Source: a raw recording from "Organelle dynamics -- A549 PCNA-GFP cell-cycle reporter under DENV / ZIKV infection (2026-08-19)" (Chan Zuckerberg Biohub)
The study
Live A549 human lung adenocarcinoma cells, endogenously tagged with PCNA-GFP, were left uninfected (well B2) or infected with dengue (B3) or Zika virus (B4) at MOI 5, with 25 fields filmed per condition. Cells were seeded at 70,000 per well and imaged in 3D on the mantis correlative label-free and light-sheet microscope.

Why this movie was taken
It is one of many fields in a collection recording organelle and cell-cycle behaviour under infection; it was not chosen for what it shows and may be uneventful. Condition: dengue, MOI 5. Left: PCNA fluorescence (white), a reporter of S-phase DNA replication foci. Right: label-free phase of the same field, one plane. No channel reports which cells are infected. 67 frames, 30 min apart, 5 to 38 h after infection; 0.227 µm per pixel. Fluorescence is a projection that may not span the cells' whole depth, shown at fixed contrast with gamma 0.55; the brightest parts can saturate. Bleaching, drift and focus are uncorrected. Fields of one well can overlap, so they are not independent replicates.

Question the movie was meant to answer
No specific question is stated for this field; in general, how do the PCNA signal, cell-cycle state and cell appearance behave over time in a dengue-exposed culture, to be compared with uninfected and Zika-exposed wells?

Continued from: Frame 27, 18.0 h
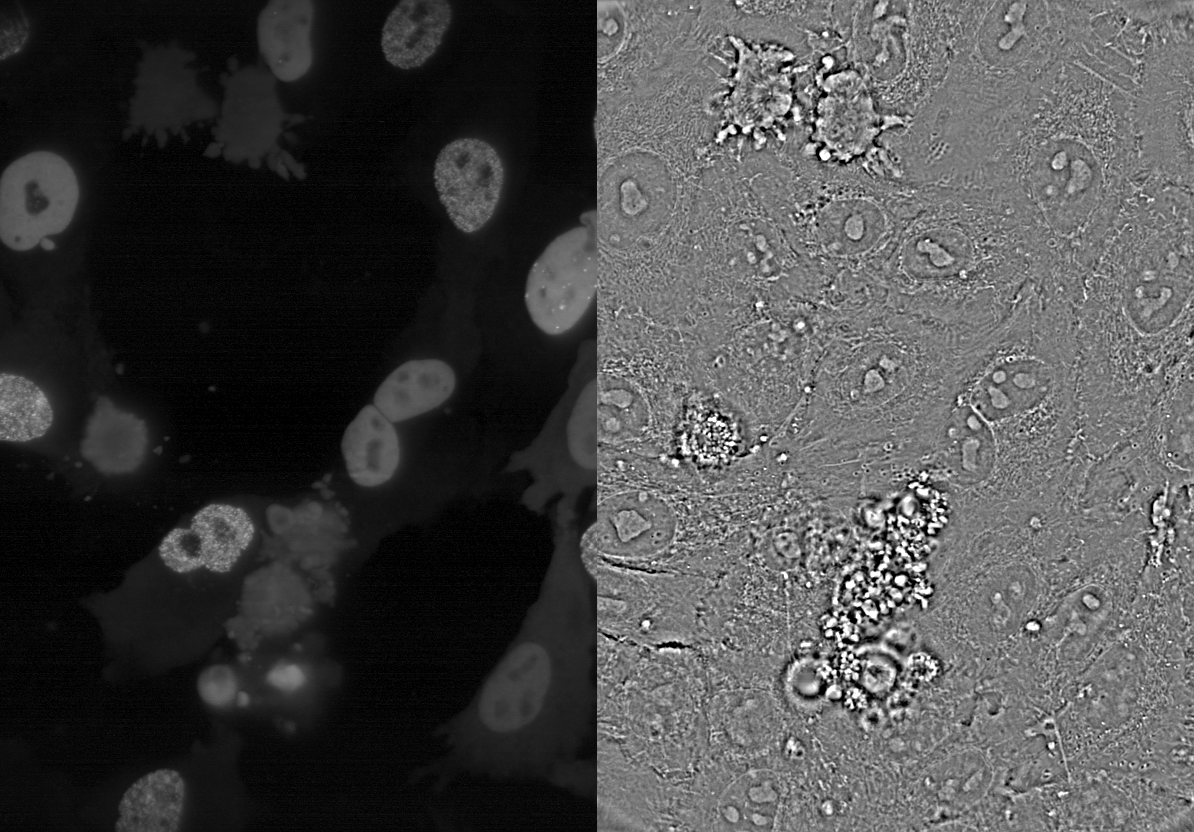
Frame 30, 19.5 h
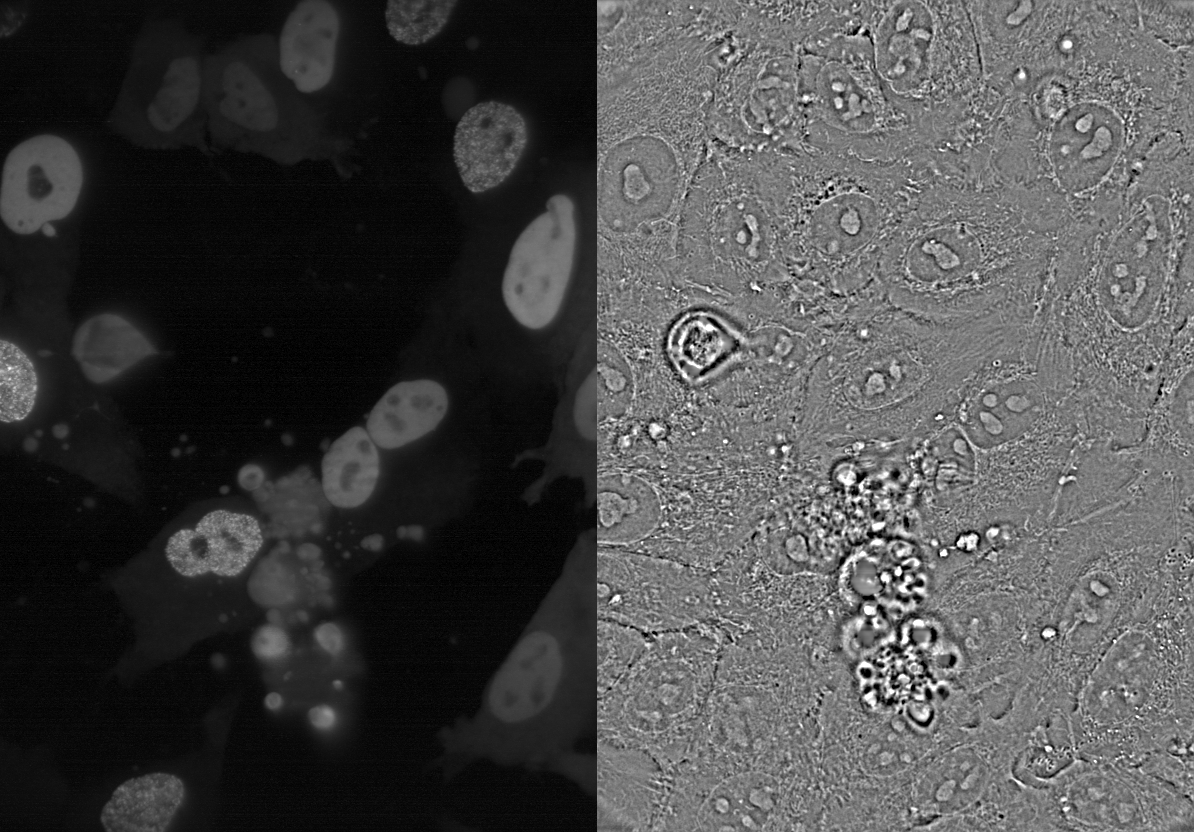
Two outcomes separate: the newest daughters recover from mitosis, while the older pair of sisters does not. The upper daughters, blebbing at 18.0 h, flatten by 18.5 h with faint nuclei already visible. By 19.5 h nucleoli are distinct and PCNA is modestly enriched, as expected from import through re-formed envelopes in early G1.

The collapsed sisters never respread. They remain blebbing and nucleus-free while PCNA-containing bodies scatter around them, strengthening the case for apoptosis. Bodies from the first dying cell still hold bright PCNA, so many are probably membrane-enclosed rather than lysed.

The flat cell with cytoplasmic PCNA does not fragment: it stretches thin processes by 19.0 h, then becomes a smooth, refractile teardrop. My "probably dying" was too firm; its fate is open.

The right-edge nucleus loses its remaining dots, consistent with G2. The deeply indented nucleus is still replicating after about 6 h, despite lying beside the dying sisters.

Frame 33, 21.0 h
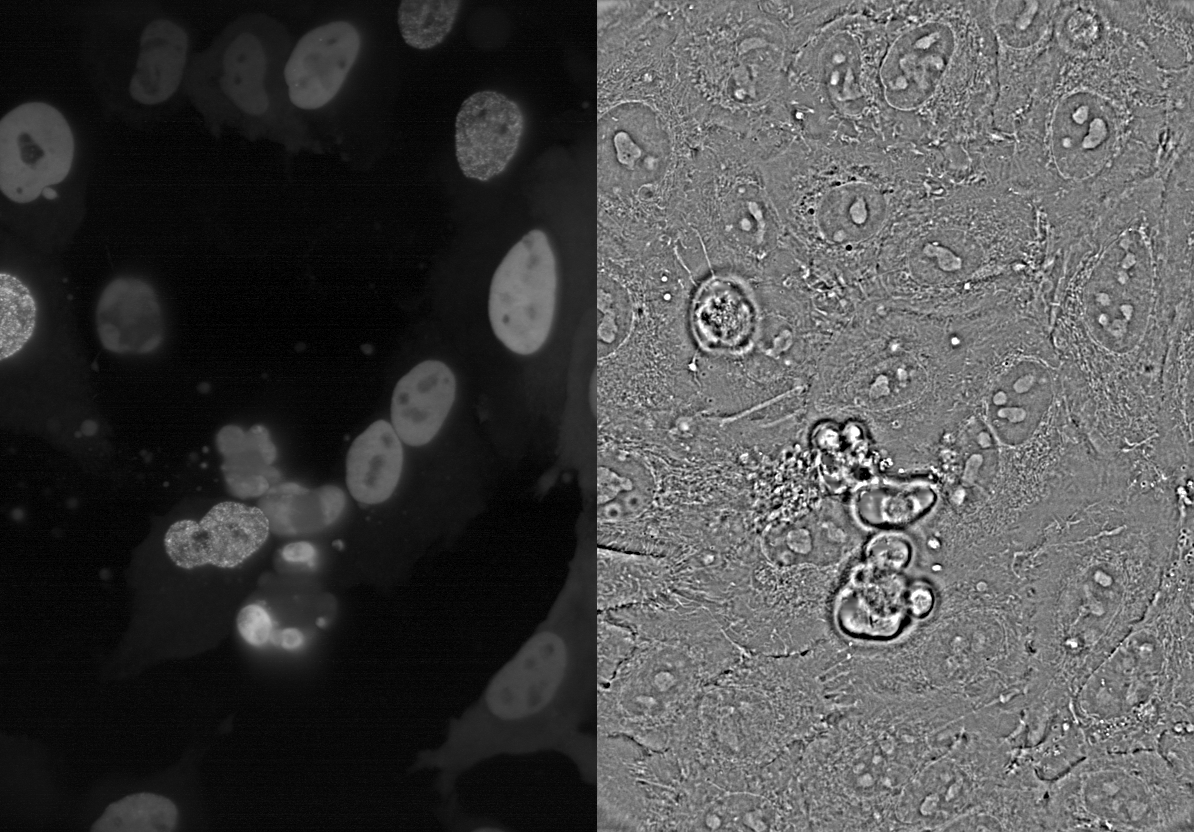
The dying cells are contracting and consolidating without lysing. The collapsed sisters lose their ragged, granular surfaces by 20.5 h and become compact, smooth-lobed bodies that still hold PCNA, so their membranes probably remain largely intact. The first dying cell's bodies rearrange into fewer, brighter ones. Some show a PCNA rim around a dimmer interior, perhaps where condensed chromatin or a vacuole excludes it. Neighbours could eventually engulf such remains, but no uptake is visible.

The former flat cell withdraws its teardrop process by 20.0 h and becomes spherical, with thin retraction fibres evident at 21.0 h. Its uneven PCNA shows no metaphase plate, so rounding alone does not establish mitosis or death.

The lower-edge nucleus loses its speckle by 20.0 h, suggesting it finished S, although it is leaving the field. The deeply indented nucleus continues replicating after about 7.5 h. The newest daughters stay spread in early G1, with only modest nuclear PCNA; similar weakness preceded the older sisters' collapse, but they show no distress.

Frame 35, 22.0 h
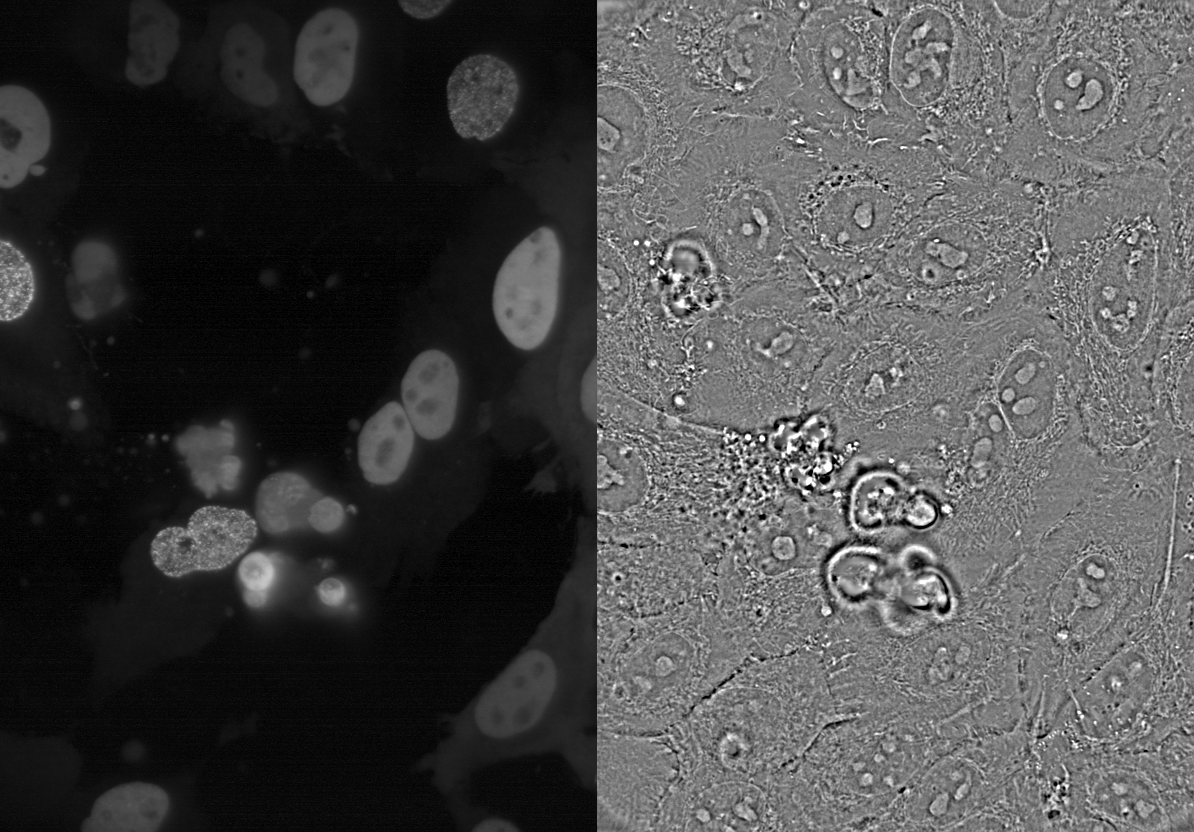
The rounded former flat cell now looks more likely to be dying than dividing. Small PCNA-containing bodies bud beside it at 21.5 h, and by 22.0 h it has shrunk into uneven, granular lobes with no metaphase plate and no paired daughter nuclei. That fits apoptotic breakup, although an abnormal division is not fully excluded.

The two collapsed sisters diverge. One becomes ragged and clustered again, so its compact, smooth state at 20.5–21.0 h was not a stable endpoint as I implied. The other rounds up and pushes out a distinct spherical lobe. The first dying cell's bodies again rearrange, and the brightest now shows a PCNA shell around a small inner spot, probably reflecting internal compartments. All these remains retain PCNA, arguing against complete lysis.

The neighbouring indented nucleus stays densely speckled about 8.5 h after entering S, so nearby death has not visibly stopped its replication. The newest daughters remain spread with weak nuclear PCNA, and the touching pair is still diffuse.

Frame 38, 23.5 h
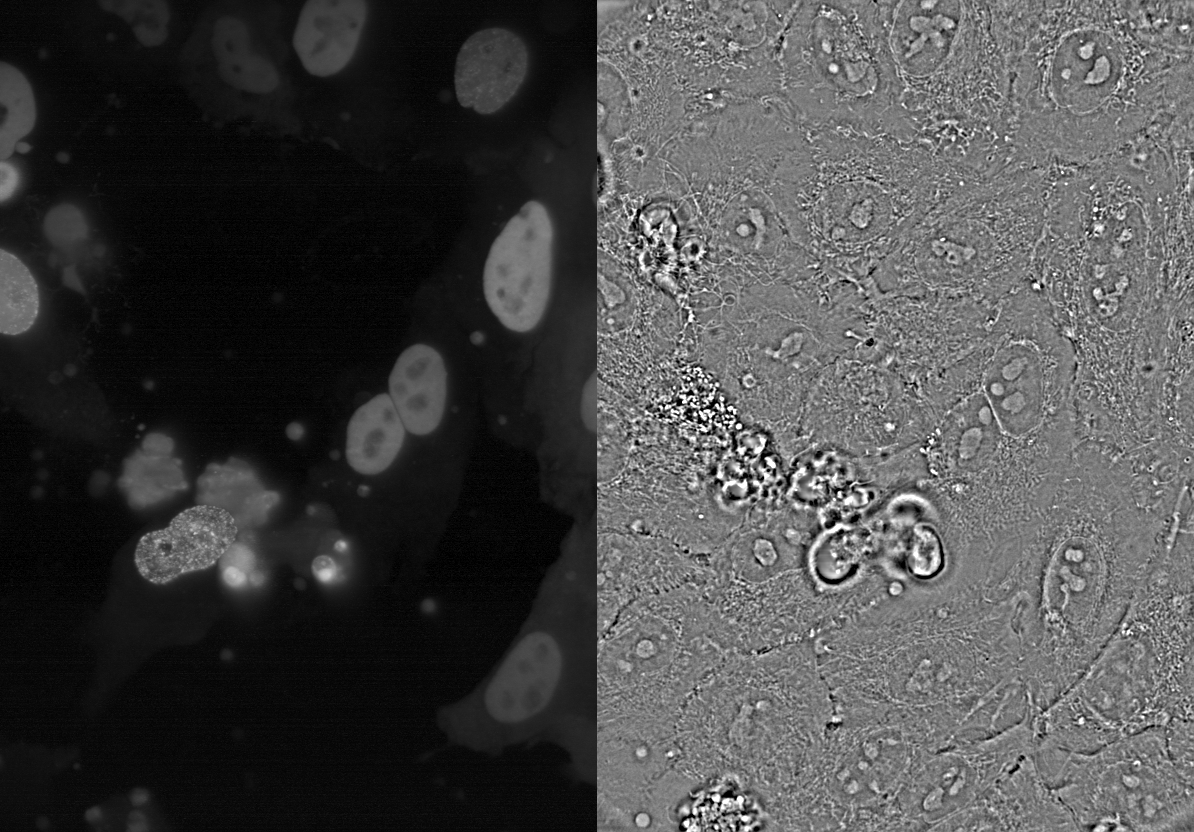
A new cell appears to be dying at the lower edge. Its nucleus, which lost its S-phase speckle by 20.0 h, is intact and diffuse at 22.5 h. By 23.0 h the cell has collapsed into a granular, blebbing cluster, and by 23.5 h only small, weak PCNA-containing bodies lie there. No rounded mitotic cell with PCNA throughout was caught, so death probably came after S phase, though partial view limits certainty.

The smoother collapsed sister also becomes ragged by 23.5 h, so both sisters again share the same state. The former flat cell remains in lobes without daughter nuclei, strengthening apoptosis.

The left-edge nucleus goes from dense speckle to sparse small dots on a diffuse background, suggesting it is finishing S. The upper-right nucleus, sister of the indented one, loses most of its foci after about 9 h without clear late clusters, while the indented nucleus still replicates after about 10 h, so the pair that entered S together has separated.

A PCNA-negative cell beside the touching pair divides. Its nucleus turns granular at 22.5 h, as in prophase; by 23.0 h it has drawn in onto retraction fibres with the nuclear outline gone and a dense band across it, probably the metaphase plate; by 23.5 h two flattened cells lie side by side. Retraction onto fibres is therefore this population's way of entering mitosis, not a stress response.

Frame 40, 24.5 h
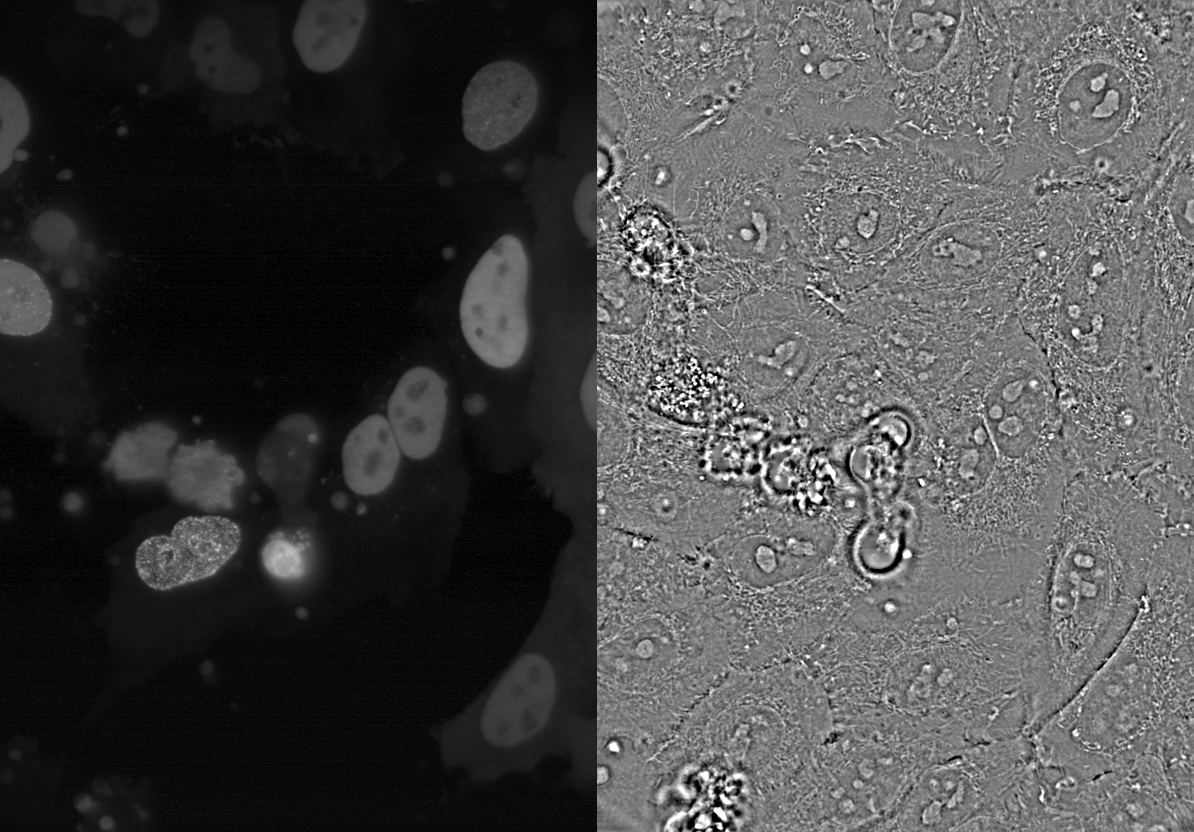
The first dying cell is still remodelling about 8.5 h after collapsing. Its two bright groups of PCNA-containing bodies give way by 24.0 h to one dominant bright mass. By 24.5 h this adjoins a smooth, dim lobe through a narrow neck, with a single bright dot inside the lobe. The bodies were therefore probably joined, or at least stuck together, rather than fully separate fragments. The sharp difference in PCNA between mass and lobe suggests a condensed nuclear remnant beside cytoplasm, though the bright part is blurred by thickness. Residual contractility or pushing by neighbours could move them; no engulfment is visible. The collapsed sisters stay ragged and retain PCNA.

Close by, the two PCNA-negative daughters rebuild nuclei, each with several small new nucleoli by 24.0 h, so a normal mitotic exit proceeds beside the corpses.

The indented nucleus advances through S phase: after about 11 h its foci are coarser and begin to outline the nucleoli, consistent with mid-S copying of perinucleolar heterochromatin. The left-edge nucleus keeps only sparse dots, still probably finishing S. The touching pair remains diffuse after 19.5 h, suggesting a prolonged G1 or arrest.

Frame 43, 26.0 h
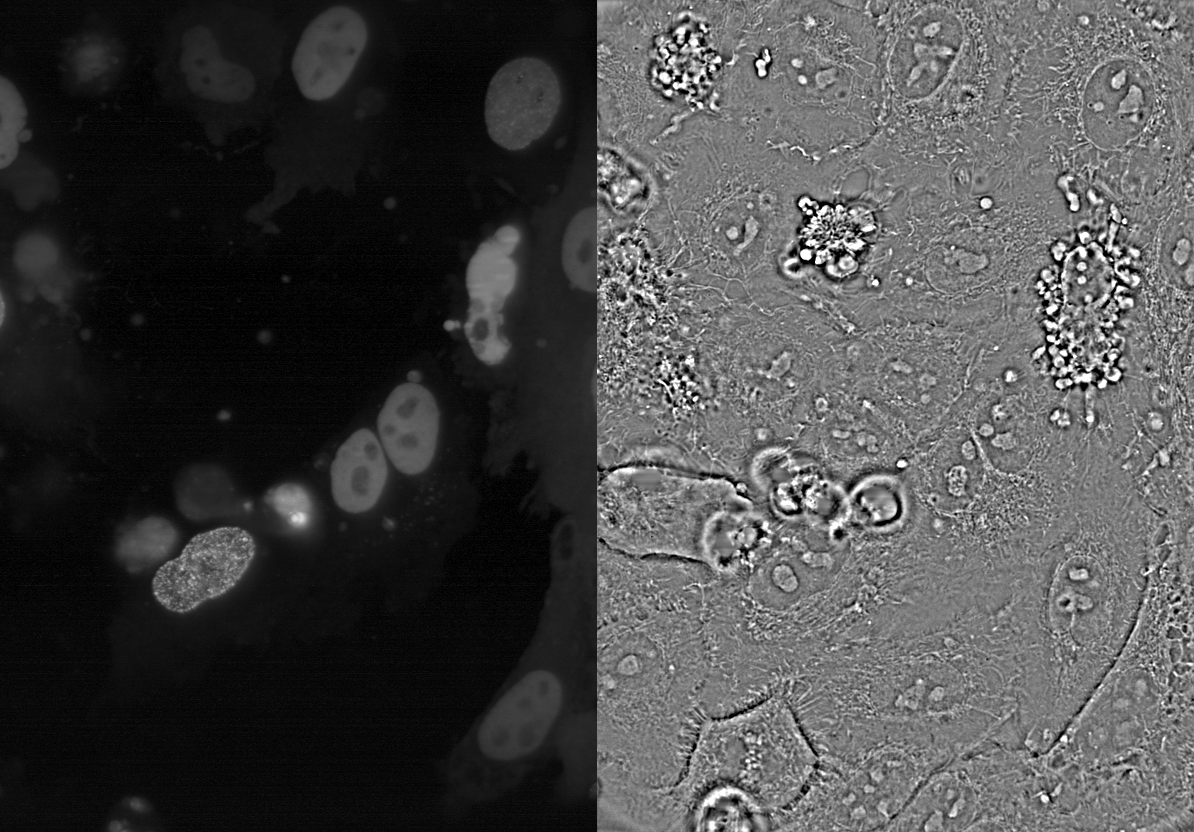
Death accelerates: three cells collapse within an hour. The large nucleus above the touching pair is the one that lost its late-S clusters at 18.0 h; it stays diffuse for about 7.5 h without dividing, a much longer G2 than the 2–4 h seen earlier. By 26.0 h its cell is covered in blebs, with PCNA in a bright, shrunken, lobed mass around a dark cavity. Because PCNA remains concentrated centrally instead of filling the cell as in mitosis, apoptosis is likelier. The central PCNA-negative cell is blebbing on retraction fibres by 25.5 h and is a compact ball at 26.0 h. One of the two newest daughters collapses into an angular nucleus and blebbing margin at 25.5 h, about 7.5 h after its birth, while its sister stays spread, so sisters need not share a fate.

The victims are not all neighbours and differ in PCNA level, so local spread or tag expression alone explains this poorly. Delayed dengue toxicity is plausible. Imaging stress alone is less so, since uninfected fields filmed the same way show no such wave of collapse, but no marker shows which of these cells is infected.

A PCNA-negative cell at the lower edge has drawn in at 26.0 h with no nuclear outline and a dense band, so it is probably in mitosis.

The indented nucleus still replicates after about 12.5 h, but its nucleolar outlines have faded and no late clusters have formed, so the advance I described is uncertain.

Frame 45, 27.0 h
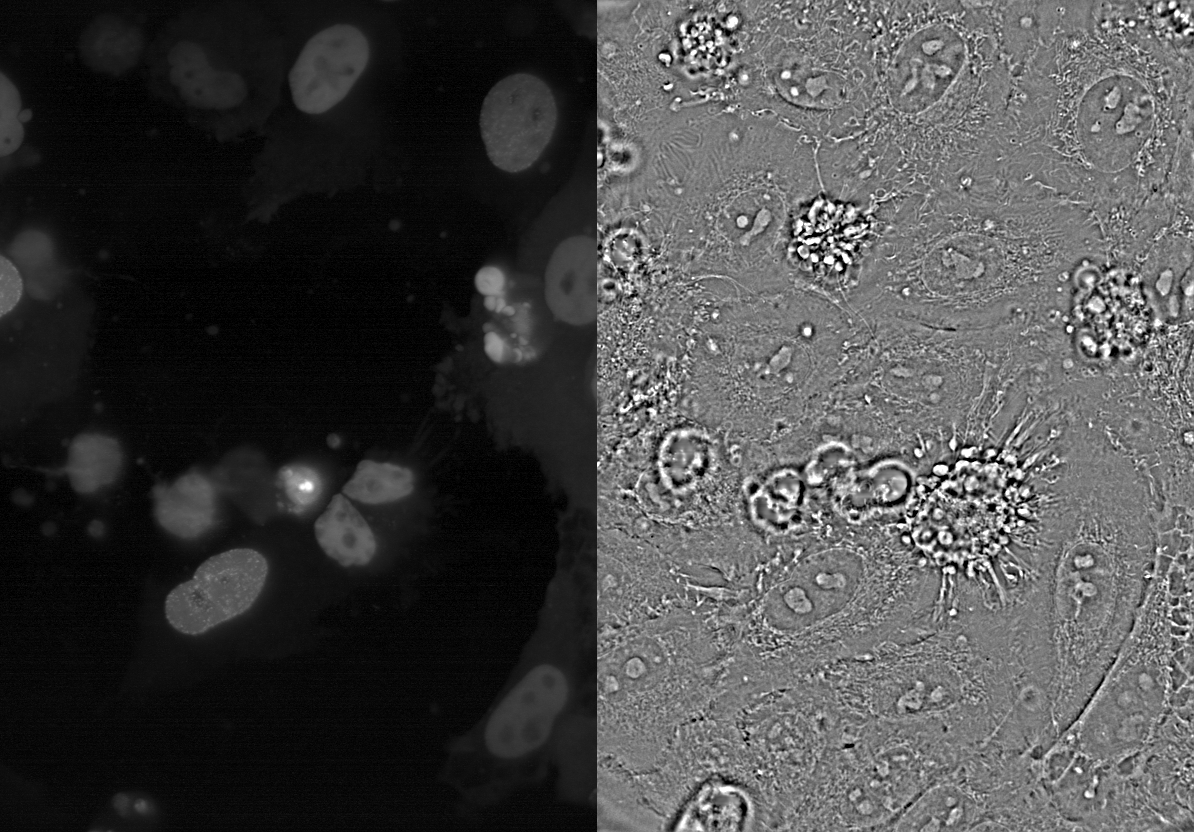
The touching pair of nuclei now collapses, and it does so as a single cell. Both nuclei are smooth at 26.5 h, but by 27.0 h they are shrunken and angular inside one blebbing body anchored by retraction fibres. They probably shared a cytoplasm all along, so my "recent G1 daughters" was likely wrong: a binucleate cell fits better. In other p53-competent cells, failed cytokinesis can cause G1 arrest, which might explain the absence of S phase over 22 h. Early apoptosis is likely, since PCNA stays nuclear rather than spreading as in mitosis.

The large nucleus above breaks into separate PCNA-containing bodies by 26.5 h, strongly supporting apoptosis. The central and upper-edge blebbing cells have not respread. The PCNA-negative lower-edge cell that held a dense band at 26.0 h behaves quite differently: two flattened halves replace it at 26.5 h and nucleoli are returning by 27.0 h, so it divided. A retracted cell at the left edge also spreads again and may have divided, but it is cut by the field's border.

The indented nucleus loses its dense speckle between 26.5 and 27.0 h, leaving sparse dots. It is probably finishing S after about 13 h, though without coarse late clusters, so premature clamp unloading remains possible.

